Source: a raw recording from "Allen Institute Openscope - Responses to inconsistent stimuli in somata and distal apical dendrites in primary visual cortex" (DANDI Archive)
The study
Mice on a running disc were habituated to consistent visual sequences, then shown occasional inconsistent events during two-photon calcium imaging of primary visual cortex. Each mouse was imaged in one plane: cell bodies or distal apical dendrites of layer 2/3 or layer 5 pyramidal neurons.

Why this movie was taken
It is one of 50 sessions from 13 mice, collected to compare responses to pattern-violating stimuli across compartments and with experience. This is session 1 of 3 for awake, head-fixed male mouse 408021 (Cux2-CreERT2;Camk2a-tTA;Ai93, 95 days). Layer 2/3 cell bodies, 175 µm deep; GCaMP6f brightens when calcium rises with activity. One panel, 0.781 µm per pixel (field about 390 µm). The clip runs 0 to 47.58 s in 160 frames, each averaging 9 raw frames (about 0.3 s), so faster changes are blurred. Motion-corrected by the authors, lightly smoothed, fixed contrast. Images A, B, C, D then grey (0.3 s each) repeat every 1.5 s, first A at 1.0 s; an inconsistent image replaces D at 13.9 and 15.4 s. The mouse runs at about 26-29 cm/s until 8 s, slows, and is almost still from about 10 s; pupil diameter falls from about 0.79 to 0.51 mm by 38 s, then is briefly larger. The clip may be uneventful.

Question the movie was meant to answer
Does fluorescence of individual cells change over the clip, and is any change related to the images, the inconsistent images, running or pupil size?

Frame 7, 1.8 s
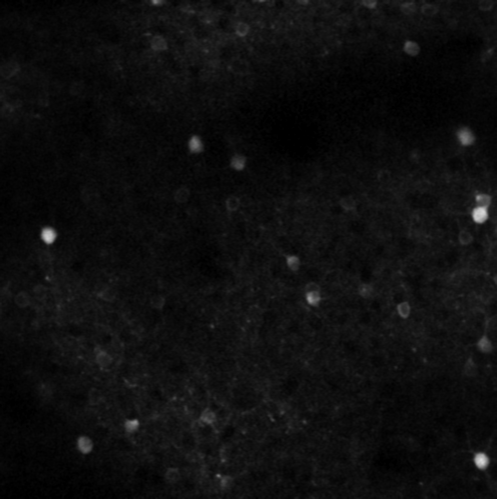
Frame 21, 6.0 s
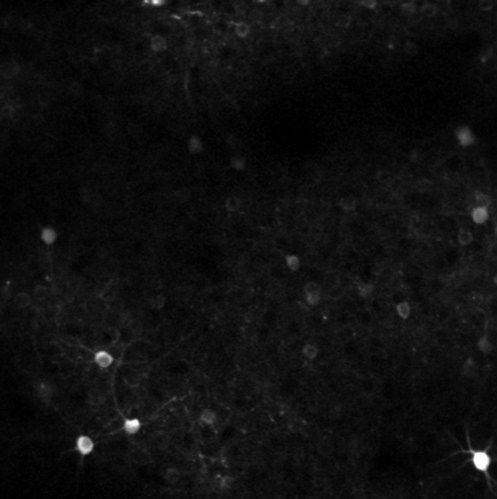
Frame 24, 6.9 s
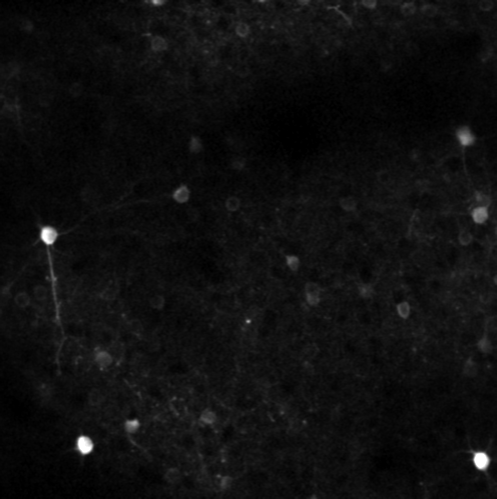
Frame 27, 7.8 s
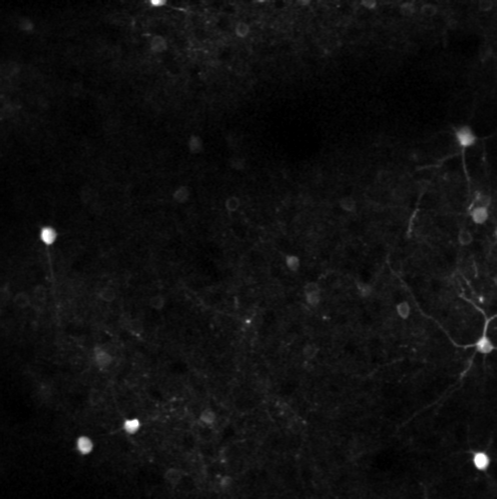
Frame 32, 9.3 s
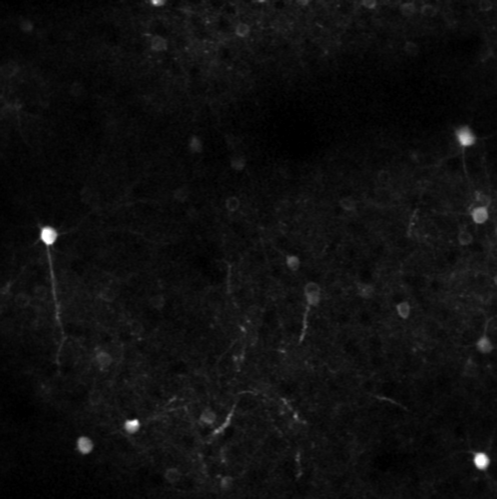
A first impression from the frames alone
A spot touching the left-edge dendrite appears to flash with the lower-edge arbor about 200 µm away, not with the dendrite it touches. Seen in close-ups: the spot is clear at 1.2, 2.7, 5.4, 13.5, 32.6 and 41.9 s, when the arbor or its hot spot is lit but the left-edge dendrite is nearly dark. It is not evident at 29.6 s, when that dendrite is brightly filled and the arbor is quiet. A short segment beside the trio's uppermost cell also lights at 13.5, 32.6 and 41.9 s. Inference: these may be distant parts of the arbor's neuron. Layer 2/3 basal dendrites usually span less than this, so an axon collateral with a bouton near the left-edge dendrite is one possibility; a crossing dendrite of another co-active cell is another. Contact alone would not show a synapse. The notes do not mention this spot.

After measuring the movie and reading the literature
Distant dot flashes with a neuron 200 micrometres away
In one 48-second clip, a bright dot about 4 micrometres from one neuron's dendrite brightened in all 14 of its bouts together with a different neuron's process about 200 micrometres away, most likely because the dot is a swelling on that distant neuron's axon, which was not traced.

No process was traced from the arbor to the dot, and the arbor was silent in the same mouse's next session. That the dot is on the arbor neuron's axon is therefore inferred. What is seen is shared timing, in one cell's worth of processes in one clip.

The dot lies about 4 µm from the left-edge neuron's dendrite; touching is not shown. All 14 of its rise bouts coincide with the lower-edge hot spot, 204 µm away, and 14 of 16 hot-spot bouts include the dot. It correlates 0.84 with the hot spot and 0.05 with the adjacent dendrite, which cannot predict it (R2 -0.30). The segment beside the trio follows less completely: 10 of 14 spot bouts.

The dot belongs to a larger set. Beads over 150 µm away chosen in one half of the clip kept their correlation in the other, 10 of 10 and 9 of 9. They reach 326 µm, in short chains without a filled shaft.

One correction matters. Two dendritic arbors cross at the lower edge. At four events, including 13.5 s, a second arbor lights without the hot spot. Four cleanly placed branches of the first arbor, the hot spot and the dot all ignore it.

The best reading (0.77) is one neuron, with dendrites near its out-of-focus body and axonal swellings farther out. No pair among 153 pairs of visible cell bodies correlates above 0.8 (maximum 0.73), so agreement this close between separate cells was not seen here. Layer 2/3 cells have extensive local axon, and their basal dendrites usually span less than this (established knowledge).

Against it, beads share a residual of 0.45-0.52 after clean dendritic drive is removed, and event sizes differ between classes. The residual nearly vanishes when the hot spot is the driver (0.11-0.15). Different scaling in axon and dendrite would explain this; so would a second co-active cell (0.17). A next-day spot 3.3 µm away fired with the arbor silent. It is probably another axon, but would refute the reading if it were the same swelling.

Processing: averaging nine frames could merge events up to 0.3 s apart, so true simultaneity is untested. The 0.8 px smoothing and motion correction cannot link points 200 µm apart, and shifts stay below half a pixel. Contrast clips the hot spot in 12 frames, which can distort event sizes but not the dot's timing. The excerpt is 48 s of a much longer session.

The source passages read do not discuss this. The nearest paper opened, PMC12121936, already groups disconnected axon pieces by activity. What remains is one clear, expected instance. It shows that another cell's axon can lie beside a dendrite and be mistaken for it; it shows no synapse.

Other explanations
1. The beads and part of the hot-spot signal belong to a second cell or axon closely co-active with the dendrites (0.17). For: the shared bead residual and unequal event sizes (2.1-2.7 s: dendrites 1.40, beads 0.65; 44.3 s: 0.49 and 0.59). Against: clean dendrites explain 0.91 of the hot spot, and 0 of 153 cell-body pairs reach r 0.8. Slow body traces and unequal signal make this an imperfect background rate.
2. Long or crossing dendrite (0.04). A crossing dendritic arbor does exist, but the spot, hot spot and clean branches ignore it at 4 of 4 events. Remote beads lack a filled shaft and reach 326 µm.
3. Spine or branch of the left-edge neuron (0.01). Against: r 0.05, cross-validated R2 -0.30.
4. Motion, neuropil, smoothing or display (0.01). Against: shifts at most 0.4 px; 0 remote pixels in shifted nulls.
Common image drive: 13 spot onsets show weak phase concentration in the 1.5 s cycle (R 0.29). This does not exclude shared drive; it could underlie rival 1.
Next-day spot: a spot about 3.3 µm away fires with the arbor silent. If it were the same swelling, the single-cell reading would be refuted. It has its own partner bead, quiet on day one, and local registration error is about 0.5 px, so another axon is more likely; a changed focal plane is not excluded.

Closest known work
Nearest: PMC12121936 (opened by keyword), which groups far-apart axon regions by correlated activity (r about 0.7-0.8) and states that one axon can appear as disconnected regions. Same logic; it uses CA3 axons. Left as new: only this instance, with dendrites and putative local axon in one cortical plane.
PMC6664352 (opened by keyword): boutons are brighter than flanking axon, and vary more than 10-fold within one neuron.
PMC8821665 (opened by keyword): barrel-cortex layer 2/3 cells have about 68 mm of axon and extensive local arbor; anatomy only.
PMC11981947 (opened by keyword): defines axon-dendrite proximity within 5 µm and separates it from synapses; electron microscopy with function.
PMC5792425 (opened by keyword): bouton structure in layer 2/3 of visual cortex; activity from cells.
PMC6974354 (abstract only): soma-dendrite coupling in layer 5.

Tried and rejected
Motion, global brightness and left-dendrite bleed-through. Distance-dependent delay: no lag at 0.3 s; added decay rises with distance (rho 0.49, p 0.003) but mixes classes, and a second decay index shows no relation (rho 0.15). Image phase: weak. Out-of-focus body trace: unreliable, not used. Dendrite average with unrefined positions: 5 of 15 of its bouts lacked a spot bout and two positions missed their branches; the crossing arbor entered the mask. Repeated with refined positions, as in checks. Bead b189 was used unrefined in checks, gave R2 0.24-0.27 there, and was left out of a check. First session-2 script returned no output, rerun as; its automatic peaks moved, so a check used registered sites.

